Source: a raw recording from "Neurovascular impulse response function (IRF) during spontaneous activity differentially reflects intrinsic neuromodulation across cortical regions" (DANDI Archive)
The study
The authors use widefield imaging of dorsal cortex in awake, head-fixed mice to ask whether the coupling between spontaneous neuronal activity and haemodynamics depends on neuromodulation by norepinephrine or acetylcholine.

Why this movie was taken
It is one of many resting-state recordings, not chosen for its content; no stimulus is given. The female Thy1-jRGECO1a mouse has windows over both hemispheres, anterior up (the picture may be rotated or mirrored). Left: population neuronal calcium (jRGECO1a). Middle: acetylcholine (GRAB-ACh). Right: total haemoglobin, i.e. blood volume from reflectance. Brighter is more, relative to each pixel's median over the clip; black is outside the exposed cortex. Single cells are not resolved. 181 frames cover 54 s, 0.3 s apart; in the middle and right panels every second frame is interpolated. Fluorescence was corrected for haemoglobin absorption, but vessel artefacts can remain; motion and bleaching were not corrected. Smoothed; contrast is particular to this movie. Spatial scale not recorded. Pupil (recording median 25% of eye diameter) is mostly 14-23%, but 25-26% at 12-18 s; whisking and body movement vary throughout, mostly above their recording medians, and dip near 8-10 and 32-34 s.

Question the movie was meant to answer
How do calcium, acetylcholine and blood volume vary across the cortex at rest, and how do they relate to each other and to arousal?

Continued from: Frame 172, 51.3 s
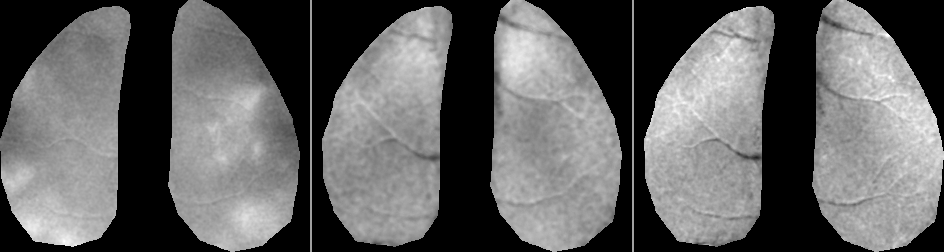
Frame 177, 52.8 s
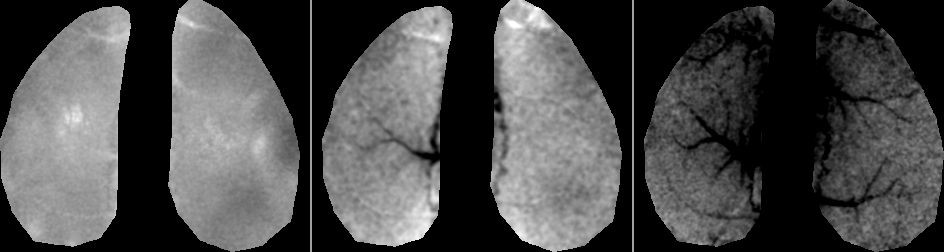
Large surface veins probably empty abruptly. Blood volume peaks across both hemispheres at 51.6 s, eases by 52.2 s, then collapses by 52.8 s within one 0.6 s sample, the deepest fall of the movie. The loss is global but greatest along the midline and in trees widening toward it, as veins draining to the sagittal sinus would. Arteriolar constriction alone is unlikely so fast. Smaller midline losses at 5.4, 12.6, 22.8 and 51.0 s also came during strong body movement, which supports a mechanical cause. My guess is that bracing raises intracranial pressure and compresses veins; brain displacement or a lighting change are alternatives.

Excitatory populations show no matching collapse: calcium is moderately high over both hemispheres at 51.9-52.2 s, paired lateral margins fire at 52.5 s, more strongly on the left, and by 52.8 s a compact left mid-cortical focus replaces a low there while a small right lateral patch remains. This local activity cannot explain the vascular loss.

Acetylcholine reaches its broadest high of the movie at 51.6 s, strongest in right frontal-medial cortex, and then declines over more than a second, fastest laterally; frontal-medial cortex is still the highest at 52.8 s. Blood peaks with it and midline vessels turn dark in GRAB-ACh, so over-correction may contribute, but the decline is gradual, as release and clearance would be.

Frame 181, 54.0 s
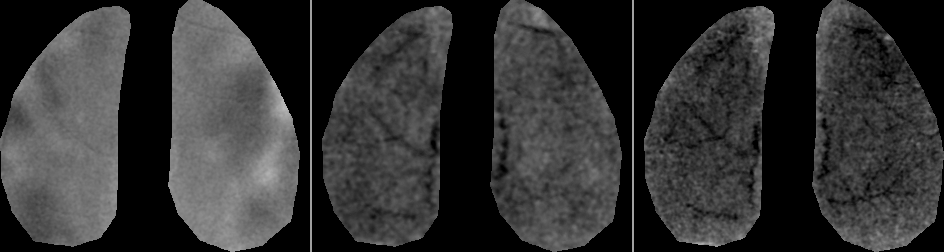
Surface veins probably refill almost as abruptly as they emptied: the dark midline trees fade by 53.4 s, within one 0.6 s sample, although blood volume overall only partly recovers. It then falls again by 54.0 s. The quick venous rebound fits released compression better than arteriolar dilation, though displacement or a lighting change remains possible. The second fall is as deep on average as the first and deeper in tissue between the large veins, but it is even and spares most of the midline-draining trees, so it probably has a different cause, perhaps arteriolar constriction or recoil.

Excitatory populations keep their own faster rhythm. Paired mid-cortical patches fire at 53.1 s, then the right lateral margin and both anterior-lateral areas at 53.4 s while both posterior-lateral areas go low. The left anterior-lateral site falls silent at 53.7 s and the right mid-lateral area by 54.0 s, perhaps through staggered inhibition or lost drive. Right marginal firing persists.

Acetylcholine falls broadly as blood rises, then further as blood falls. Neither over- nor under-correction alone explains both steps, so waning release with clearance is plausible, but motion or lighting could contribute.

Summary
In this awake mouse's cortex, excitatory neurons, cholinergic axons and blood vessels fluctuate on different spatial scales. Excitatory populations form mostly bilateral, sub-second patterns. Firing moves between the lateral margins (0.0 s) and mid-cortex, with strong paired bursts (2.7, 9.3-9.6, 12.9, 20.4 s), some of them 0.3 s after widespread lows (9.0, 14.7, 20.1 s), occasional one-sided foci (19.8, 29.4 s) and deep regional lows (38.1, 44.4 s). Ongoing whisker, face and limb input is a plausible cause. Acetylcholine repeatedly rises in frontal-medial cortex, most on the right (15.9, 24.0, 29.4, 34.2, 43.2 s), with its broadest rise at 51.6 s, and often falls within 0.6-1.2 s. Basal forebrain release is probable, but motion or imperfect haemoglobin correction remains a real concern. Blood volume changes mostly across both hemispheres, with rises at 8.4, 10.8, 21.6, 34.8 and 41.4 s that suggest arteriolar dilation. Veins near the midline lose blood briefly during strong body movement (5.4, 12.6, 22.8, 51.0, 52.8 s), while calcium keeps its own local rhythm.

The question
The movie answers partly. Calcium is the most regional signal: the field-wide mean carries about half of its variance, against roughly three quarters for acetylcholine and blood volume. Once that mean is removed, regional blood volume follows regional calcium by about 0.6-1.2 s (correlation about 0.4), so local coupling is present beneath the global swings. The clearest case is frontal and lateral firing at 9.3-9.6 s followed by dilation there at 10.2-10.8 s; another is 36.3 to 37.2 s. Acetylcholine and blood volume rise and fall together with almost no lag, which could be shared arousal drive or residual absorption. Frontal acetylcholine rises as both movement lulls end (10.2, 34.2 s) and loosely follows pupil size over 2 s averages (correlation about 0.5), with exceptions: at 15.0 s it is at its lowest while the pupil is enlarged. Norepinephrine was not measured, and a single minute cannot show whether neuromodulation sets coupling.

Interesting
1. Frontal acetylcholine pulses favour the right and sometimes accompany right mid-cortical firing (29.4, 34.2, 43.2 s), though not at 46.8 s, and the link over the whole clip is weak. A specific motor state may recruit frontal-projecting cholinergic axons. The recurrence is secure; release is moderately likely. The right side also tends to dip lower in troughs, so sensor expression or optics may explain the asymmetry. Test with a ligand-insensitive GRAB mutant, motion registration, cholinergic-axon calcium imaging and limb and face video.

2. Lateral and mid-cortical populations sometimes alternate, and deep calcium lows follow firing (38.1, 44.4 s). Face and limb networks may suppress each other, or thalamic drive may switch between them. The tendency is modest (correlations of about -0.1 to -0.3 once the common signal is removed), and the mechanism is unknown. Test with lagged correlations across recordings, inhibitory-neuron imaging and thalamic silencing.

3. Midline-draining veins lose blood in brief events, the largest at 52.8 s, without a matching calcium collapse; the five clearest all fall in 2 s periods of strong body movement. Bracing could raise intracranial pressure and empty veins. The link with movement is fairly good; the mechanism is a guess, because displacement could mimic it. The even second fall at 54.0 s probably differs. Test with abdominal electromyography, intracranial pressure, vein-diameter imaging and an illumination reference.

